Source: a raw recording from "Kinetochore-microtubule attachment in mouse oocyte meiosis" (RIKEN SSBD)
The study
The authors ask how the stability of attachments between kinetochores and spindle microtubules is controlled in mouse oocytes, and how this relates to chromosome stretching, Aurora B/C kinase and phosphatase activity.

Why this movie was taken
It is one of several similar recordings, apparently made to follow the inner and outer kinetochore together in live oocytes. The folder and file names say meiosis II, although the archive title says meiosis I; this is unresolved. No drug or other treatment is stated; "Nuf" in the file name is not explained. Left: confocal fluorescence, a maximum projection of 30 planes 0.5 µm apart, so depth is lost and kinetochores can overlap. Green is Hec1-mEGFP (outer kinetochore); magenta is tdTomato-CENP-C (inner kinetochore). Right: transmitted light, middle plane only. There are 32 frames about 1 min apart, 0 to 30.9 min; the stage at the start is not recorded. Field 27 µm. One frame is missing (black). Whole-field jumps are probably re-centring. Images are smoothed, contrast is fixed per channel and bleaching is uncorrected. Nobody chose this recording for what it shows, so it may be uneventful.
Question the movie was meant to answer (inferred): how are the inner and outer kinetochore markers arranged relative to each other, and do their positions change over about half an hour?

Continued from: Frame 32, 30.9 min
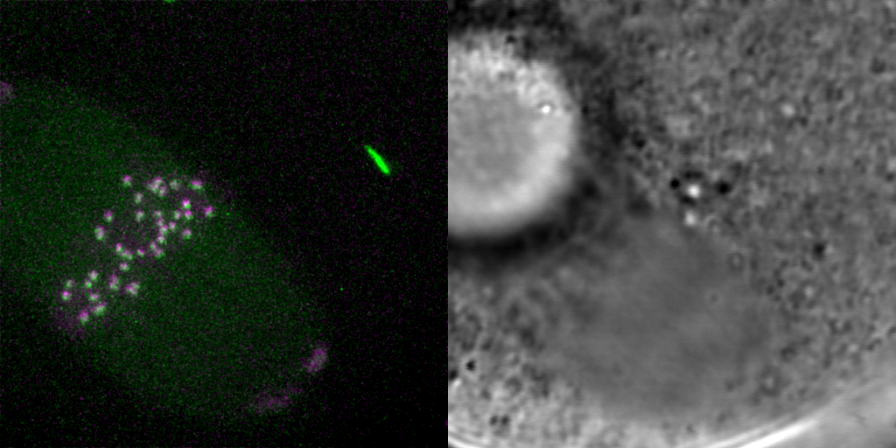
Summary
The oocyte's bipolar spindle, with broad poles probably built from MTOCs, held its chromosomes near the equator from 0 to 30.9 min. Pole spacing stayed about 25 µm when both poles could be located, and no chromosome sets separated. The kinetochore band widened slightly around 4 to 7 min and again at 16.9 to 19.9 min, then narrowed gradually: the spread (standard deviation) of kinetochores along the axis fell from about 1.6 to 1.2 µm by 30.9 min, while the distance from band to visible pole stayed near 12.7 µm. This fits late prometaphase or metaphase with forces balanced overall and modest late gathering, though tilt of the plate may contribute.

Within that balance, kinetochores kept moving by about 0.3 to 1 µm. An off-band kinetochore went poleward by 4.0 min and came about 1 µm back between 7.0 and 10.0 min. A mid-band file formed at 7.0 min and loosened by 8.0 min; a kinetochore at the band's edge stepped poleward by 12.0 min and back by 14.0 min. The band tilted by 16.9 min, and an outlying kinetochore moved in and out between 20.9 and 30.9 min. Probably Hec1 kept kinetochores on microtubule ends that alternately grew and shortened, while chromosomes swivelled; microtubules were not labelled, and rotation in depth could mimic some steps. Large displacements were shared by spindle and cytoplasm, so they were not spindle migration. Kinetochore CENP-C signal fell to about half and Hec1 signal did not, most simply from tdTomato bleaching.

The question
Largely answered at the level of averages. Hec1 and CENP-C overlap at essentially every resolved kinetochore from 0.0 to 30.9 min, so both layers stay together while whole kinetochores move. Their centres are not randomly arranged. Once a constant shift between the two channels (about 0.08 µm) is removed, Hec1 is displaced toward one pole in that pole's half of the band and toward the other pole in the other half, about 25 nm each way (a difference of 54 ± 6 nm between halves). The displacement is greatest along the spindle axis and absent across it, and two sister recordings with spindles at other angles show the same. Hec1 therefore lies poleward of CENP-C on average, as expected of the outer layer held by microtubules. The size is an underestimate, since depth is lost and some kinetochores in each half may face the other pole. It shows no progressive change (about 43, 66 and 54 nm, each ± 10 to 12, in successive thirds). What stays open is the spacing, or any stretching, at single kinetochores. Fitting both centres in three dimensions in the raw stacks, with bead correction, would be needed. Sister or homologue pairs were not securely identified, so chromosome stretching is also untested.

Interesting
First, the tdTomato-channel polar caps often form two patches about 4 µm apart (7.0, 24.9, 30.9 min). These could be parts of an MTOC ring; in two sister recordings the caps look curved or ring-like. I am fairly confident of MTOC location, but unsure whether CENP-C is truly there; pericentrin staining and an oocyte without tdTomato-CENP-C would test both.

Second, Hec1-only bodies lie outside the spindle, and one alternates between round (24.9 min) and rod-shaped (30.9 min). A sister recording has longer Hec1-only needles, and an earlier-stage meiosis I oocyte has a network of Hec1 fibres in the cytoplasm. Tumbling pieces of such fibres seem likely, with moderate confidence; whether they are polymers of expressed Hec1 with its partners or coated microtubules is unknown. Lowering the Hec1-mEGFP dose, staining tubulin and endogenous Ndc80 subunits, and tracking shape in three dimensions would test this.

Third, an outlying kinetochore makes repeated inward and outward swings from 20.9 to 30.9 min without stably joining the band, even as the band narrows. It may have an unstable or incorrect attachment, but this is low confidence, since normal oscillation or rotation could suffice. Faster three-dimensional imaging with labelled microtubules and chromosomes, then cold-stable microtubule staining, could distinguish these.

